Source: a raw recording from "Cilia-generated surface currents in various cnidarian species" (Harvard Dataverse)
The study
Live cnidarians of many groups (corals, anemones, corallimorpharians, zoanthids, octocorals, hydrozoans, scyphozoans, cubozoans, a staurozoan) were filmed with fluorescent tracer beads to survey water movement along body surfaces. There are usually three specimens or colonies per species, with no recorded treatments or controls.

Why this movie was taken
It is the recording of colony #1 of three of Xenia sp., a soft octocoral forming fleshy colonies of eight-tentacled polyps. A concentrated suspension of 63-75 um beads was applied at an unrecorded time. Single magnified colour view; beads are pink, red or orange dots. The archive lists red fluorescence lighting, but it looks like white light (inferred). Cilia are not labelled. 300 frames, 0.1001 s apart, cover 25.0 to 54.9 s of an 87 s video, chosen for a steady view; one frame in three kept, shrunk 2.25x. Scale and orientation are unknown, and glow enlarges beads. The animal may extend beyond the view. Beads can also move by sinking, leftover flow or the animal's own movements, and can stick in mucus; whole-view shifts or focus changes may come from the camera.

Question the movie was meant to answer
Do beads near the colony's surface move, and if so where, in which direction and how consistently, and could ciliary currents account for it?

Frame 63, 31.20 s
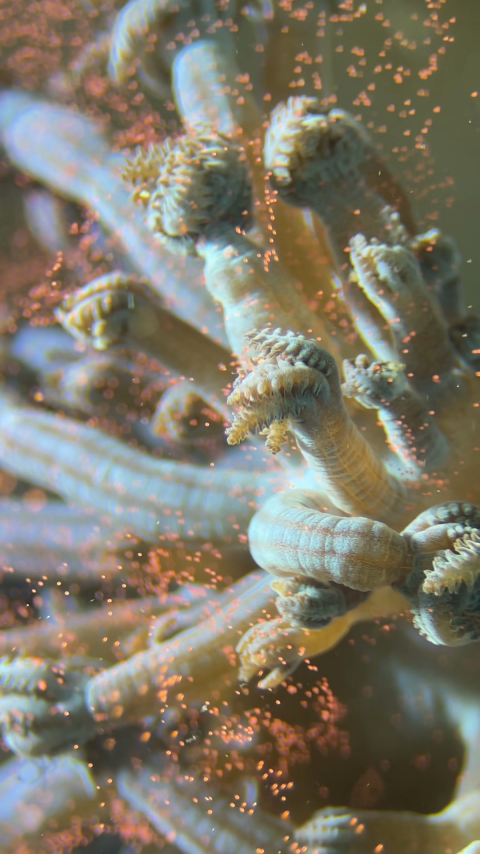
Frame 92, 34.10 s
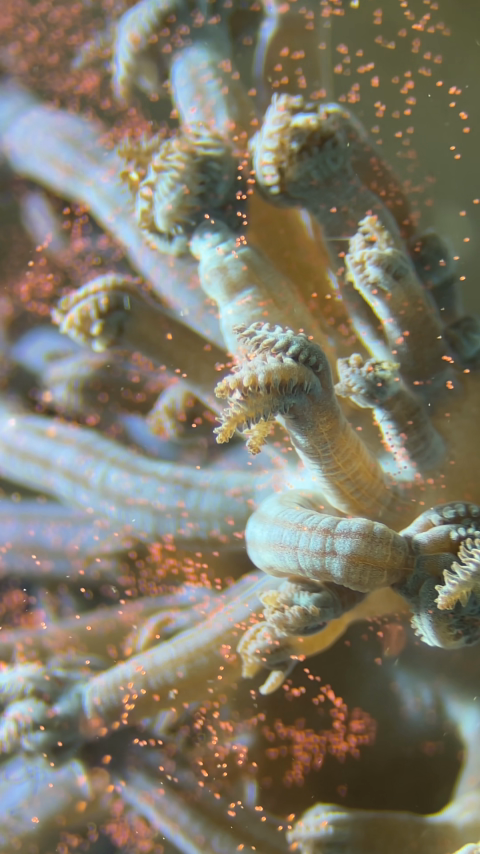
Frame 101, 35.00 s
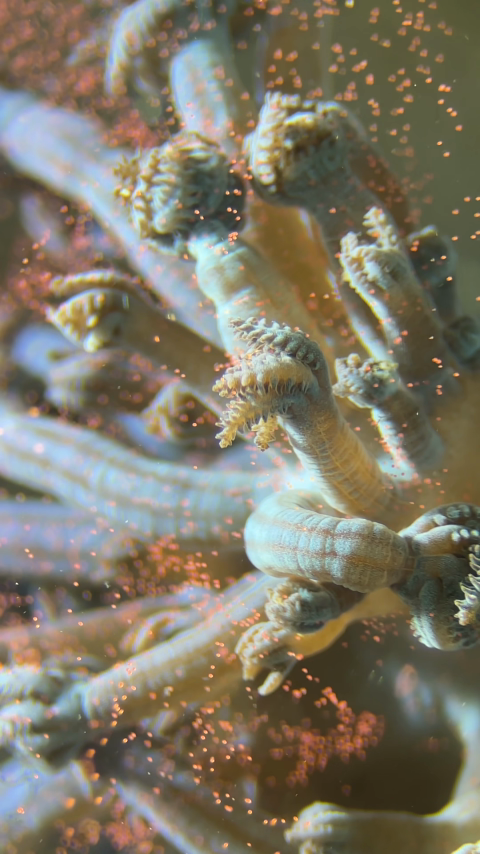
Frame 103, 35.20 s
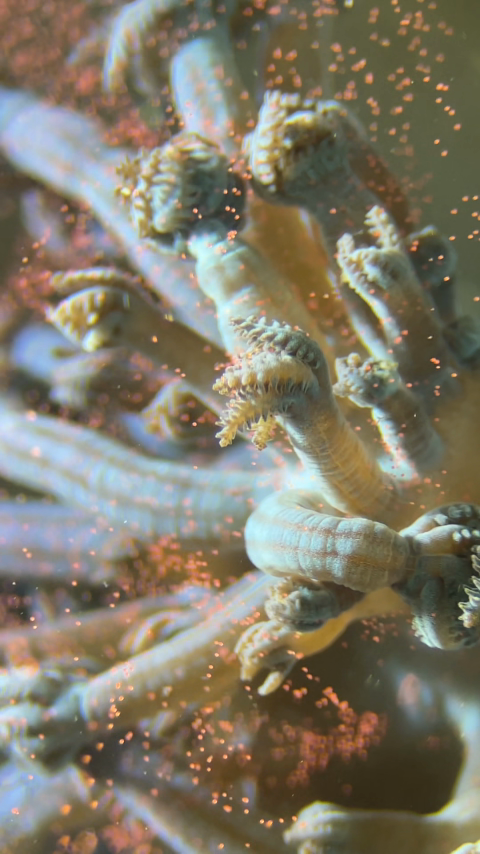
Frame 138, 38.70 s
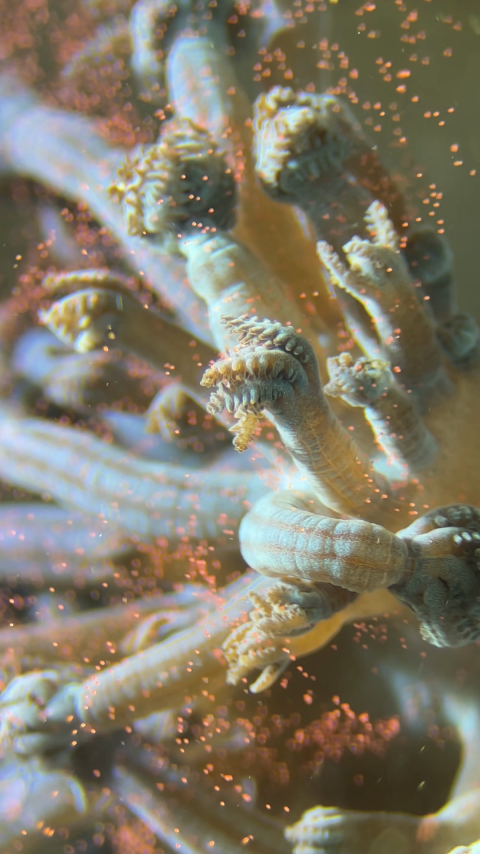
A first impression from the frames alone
One polyp's whole-crown closures come at shortening intervals. The frames show fast tentacle folding near 31.6, 39.9, 45.4, 49.8 and 52.8 s, followed by slower reopening, with the column almost still. The gaps shorten from about 8 to 5.5, 4.5 and 3 s. Pulsing xeniids contract muscularly and recover elastically. The inference is that this polyp's local pacemaker is recovering after bead delivery, so this may be the restart of pulsing rather than its steady state. Only four gaps are available, so chance drift or arousal by beads is also possible.

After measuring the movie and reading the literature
One coral polyp's beats quicken, possibly by chance
One polyp of a pulsing soft coral closed its crown five times at intervals falling from about 8 to 3 seconds, but none of seven timed neighbours shortened at every beat, and so short a series from one chosen polyp cannot be told from irregular beating.

Two tests the claim needs could not be run: following this polyp through the remaining 32 s, and comparing puffs with and without beads. The cause of any quickening is therefore untested, and the statement below covers one polyp.

Xenia polyps close their tentacles quickly by muscle and reopen slowly (established knowledge). In 1 of 8 polyps with at least four timed gaps, every gap was shorter than the last. This polyp closed at 31.1, 39.3, 44.9, 49.4 and 52.4 s, giving gaps of 8.2, 5.6, 4.5 and 3.0 s. Folding is plain by eye and the stalk is almost still. For about 6 s before the first closure the crown was spread and no closure was seen.

Is it more than irregular beating? Four gaps fall in order once in 24 times. Allowing for choosing among eight polyps, such a run appears 56% of the time, or 19% if it must also fall 2.7-fold. None of the seven neighbours shortened at every gap; one lengthened. Yet five of seven lean towards shortening once early double events are handled, with joint p of 0.07-0.12, or 0.27-0.45 with them left in. A weak shared quickening is neither shown nor excluded.

Movie 2 shows the same bent column and small polyps and is probably the same colony, which fits the source's repeated recordings. The polyp matching by position showed no closure-sized motion in 23.3 usable seconds, while a similar polyp in the same movie was detected. The match is inferred and the order of filming unknown. Movie 3 is too poorly countable to test a restart.

Could the recording have produced it? Keeping one frame in three limits timing to about 0.1 s, far below the changes in gap, and no repeated frames were found. The excerpt matters more: it starts after an unrecorded bead delivery, hides earlier closures, and stops after four gaps, so a local run can look like a trend. Projection may hide weak closures of neighbours seen at poor angles. A whole-view jolt and a smaller movement both fall inside the first gap.

A link to the central polyp (3 of 5 closures, p 0.008, one of 36 pairs) is only a lead.

The nearest paper opened, PMC12377810, describes steady pulsing averaged over cycles; others report mean rates of 21-41 per minute. The source, PMC13111671, mentions pulsation generally without timing closures in the passages read. Pulsing is known. What remains new is the beat-by-beat shortening in one polyp, and it is not established beyond chance.

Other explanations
(a) Restart after bead delivery or handling, the reader's inference (about 20%). For: about 6 s of silence, beads dense around the crown at 25-26 s, smooth shortening, weak lean in neighbours. Against: one neighbour lengthens; neighbours were already closing in the first 10 s. In movie 2 the polyp matched by position (about 265, 275 px) never exceeded 2.8 times its resting motion in 23.3 usable seconds, whereas target closures reach 6.9-16.1 times and a similar small polyp in movie 2 was detected at 4.2-6.1 times. Identity is inferred and filming order unknown, so this says only that the polyp may also be silent. 
(b) The 35.1 s jolt or the 32.9 s movement altered the first gap (about 10%, may combine with others). The three later gaps still fall, but three falling gaps occur once in six orders. 
(c) Triggering by central polyp D (about 5%). D leads by 0.2-0.3 s in 3 of 5 target closures (circular-shift p 0.008, but 36 pairs compared, so not significant after correction), with a weak fourth near 52.5 s; D also closed alone at 37.1 s, and at 39.3 s the target came first. 
(d) Camera drift or passing beads imitating closures: excluded by visible folding and a quiet stalk.

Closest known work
Nearest opened: PMC12377810 (passages). Same: Xenia tentacle pulsation, fast upward stroke and slower opening. Differs: single settled polyps, steady pulsing (example period 1.95 s), averaged over cycles; no trend after a disturbance in the passages read. PMC10472534 (passages): X. umbellata at 21-39 beats per min, counted per minute on one polyp; the present neighbours average about one closure per 4 s and are irregular. PMC10651030 (passages): 41 per min falling to 25 under acidification; rates only. PMC13111671 (passages): source paper, pulsation in general terms. Abstracts only: PMC9537297, PMC7316076 (warming and nutrients), PMC3882753 (nerve-coordinated contractions in Hydra). Left as new: only a beat-by-beat shortening in one polyp, which is not established as more than chance. The search covers titles and abstracts only.

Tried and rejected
My first version said neighbours showed no common trend; the joint test showed a weak, non-significant lean to shortening, so that was withdrawn. Automatic detection counted some reopening movements as events (doublets in F and H, possibly J, and polyps in movies 2 and 3), so neighbour trains are approximate and results depend on doublet handling. ROI L overlaps polyp D; I and Ap had no clear events. Cross-correlation of the target with D, F, L and Ap gave low shift p values, but L and Ap are contaminated by neighbours and F did not hold in the event test. The rest-phase measure depends on threshold and one script stopped early. Movie 3 begins with pipetting in view but its detector confused closing with reopening and only two polyps were countable.

